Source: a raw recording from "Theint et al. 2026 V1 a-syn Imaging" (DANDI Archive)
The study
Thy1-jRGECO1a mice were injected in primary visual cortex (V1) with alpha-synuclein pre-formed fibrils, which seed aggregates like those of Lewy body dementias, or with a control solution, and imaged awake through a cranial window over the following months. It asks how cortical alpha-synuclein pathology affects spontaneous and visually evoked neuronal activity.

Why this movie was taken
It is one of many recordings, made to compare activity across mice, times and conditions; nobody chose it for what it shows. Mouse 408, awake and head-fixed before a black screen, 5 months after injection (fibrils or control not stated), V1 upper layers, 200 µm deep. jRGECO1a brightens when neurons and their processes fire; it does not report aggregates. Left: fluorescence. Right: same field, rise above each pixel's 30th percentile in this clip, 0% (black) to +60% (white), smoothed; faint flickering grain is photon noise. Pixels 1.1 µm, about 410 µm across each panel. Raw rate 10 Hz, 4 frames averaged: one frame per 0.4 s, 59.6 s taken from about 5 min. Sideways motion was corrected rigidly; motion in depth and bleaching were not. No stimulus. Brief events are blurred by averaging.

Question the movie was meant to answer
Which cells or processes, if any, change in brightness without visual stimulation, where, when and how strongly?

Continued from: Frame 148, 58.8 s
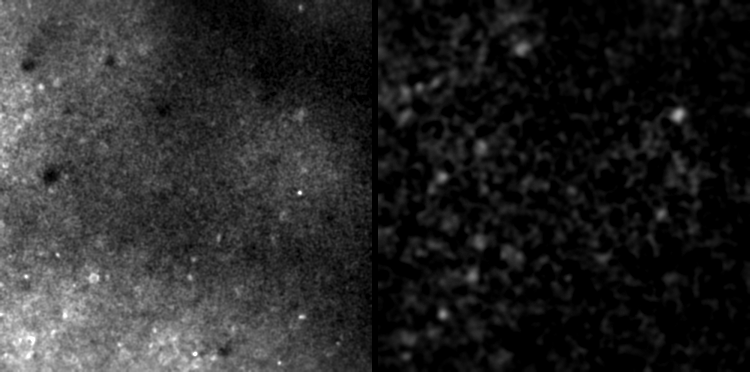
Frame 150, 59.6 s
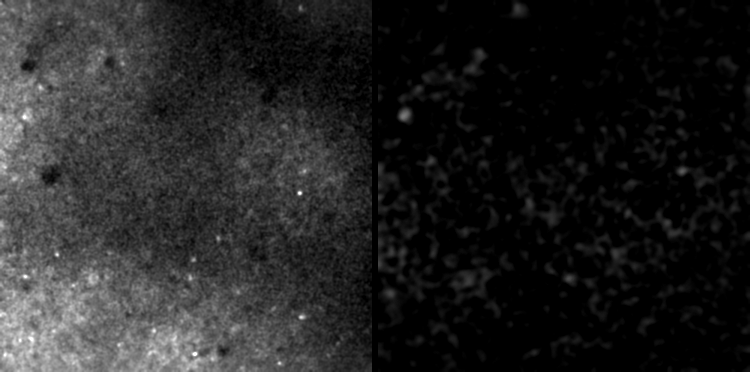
The clip ends with the network almost silent apart from one brief, probable burst. In the upper bright tissue, a neuron between a small vessel and the large vessel, only faintly raised at 58.8 s, reached the top of the scale at 59.2 s while the surrounding neuropil fell to rest. It is the marginal neuron seen firing in several earlier episodes, including 14.0, 27.2 and 48.8 s. A short extension beside it, perhaps a dendrite, rose weakly too. Now the soma is only moderately raised, as expected when firing stops and calcium is cleared. A weaker source by the other small vessel faded alongside it, and the far-tissue soma of 58.8 s has gone quiet.

Across this minute, individual neurons fire sparsely without visual stimulation, some of them many times. On top of this, neuropil calcium rises and falls across the whole field in about twenty brief events of 4 to 19%, most often and most strongly in the last 12 s, and more somata fire when it is high. The fixed puncta and vessels show too little movement in depth to explain either. No fibril effect can be inferred.

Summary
Neurons in awake V1 fire without visual stimulation because recurrent cortical input, thalamic drive and behavioural state can bring them to threshold. Firing admits calcium, which brightens jRGECO1a in somata and neuropil until it is cleared. Over this minute roughly 200 soma-sized sites flashed, most for 0.4 s or less, and almost half did so more than once. One compact source at the edge of the lower bright tissue fired in about 13 separate episodes, while two fixed puncta beside it stayed steady.

Neuropil calcium also rose across the whole field about twenty times, by 4 to 19%, for example at 3.2, 4.4, 13.6, 18.4, 25.2, 38.0, 43.2, 52.4, 54.8 and 58.0 s, and most strongly at 49.6 s. More somata were active when neuropil was high. Rises often ended within 0.4 to 0.8 s, as fast as this indicator allows: its half-decay in anaesthetised mice of these lines is 0.11 to 0.18 s [PMC6181368]. Near silence returned between them, for example at 11.6, 21.2, 31.6 to 33.6, 46.4 and 53.6 s. Shared activity was strongest in the last 12 s. The clip ended almost silent after one probable burst at 59.2 s.

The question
Largely answered for this clip. Soma-sized sources, mostly in and around the brighter tissue, brighten without a stimulus, commonly by 30 to 80% and up to about a doubling in the lower-far-margin neuron at 1.2 and 54.8 s. Neuropil rises by a similar fraction nearly everywhere; the dim corner looks spared mainly because the display damps dim tissue. A few rises were patchy, such as 38.0 s, when one corner reached 18% against 5 to 9% elsewhere. Depth motion is a minor confound: puncta and vessel gaps keep their contrast to within about 10%, several rings appear only when their cell fires while puncta beside them do not change, and the brightest isolated punctum hardly follows the field. Small focus effects on the faintest somata remain possible. Individual processes are not securely resolved. Spike counts, the driver of the shared rises and any fibril effect cannot be obtained from this clip.

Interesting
1. The field-wide rises are coherent over 400 µm and accompany somatic firing. In V1, neuropil fluctuations are known to be coherent over at least 200 µm [PMC5519560], and spontaneous fidgets reach neurons throughout visual cortex [PMC9512619], so arousal or small movements are plausible drivers. Confidence: high that the rises are calcium, low on cause. Test: record running, face movement and pupil size with the same imaging.

2. Neighbouring neurons sometimes brightened in staggered order, as at 14.0 to 14.4, 48.4 and 56.4 to 57.6 s. Over the whole clip, though, cells within 40 µm were not clearly co-active more often than when onset times were shuffled among cells, so local recurrent excitation is not needed to explain it. Confidence: moderate. Test: the same comparison over the full recording, then single-cell photostimulation.

3. Somata and neuropil can separate: about ten somata stood out at 39.6 s over near-resting neuropil, which rose 0.4 s later and outlasted them. Neuropil probably also reports long-range axons and layer 5 dendrites, since layer 5 expresses more strongly in these lines [PMC6181368]. Confidence: low to moderate. Test: image several depths at once.

4. Compact bright puncta persisted throughout without clear transients. They may be indicator held in lysosomes, known for jRGECO1a [PMC4846379, PMC6181368], or lipofuscin; nothing here links them to alpha-synuclein. Confidence: high that they persist, low on identity. Test: spectral imaging, uninjected controls, and LAMP1 and phospho-synuclein staining of the same tissue.

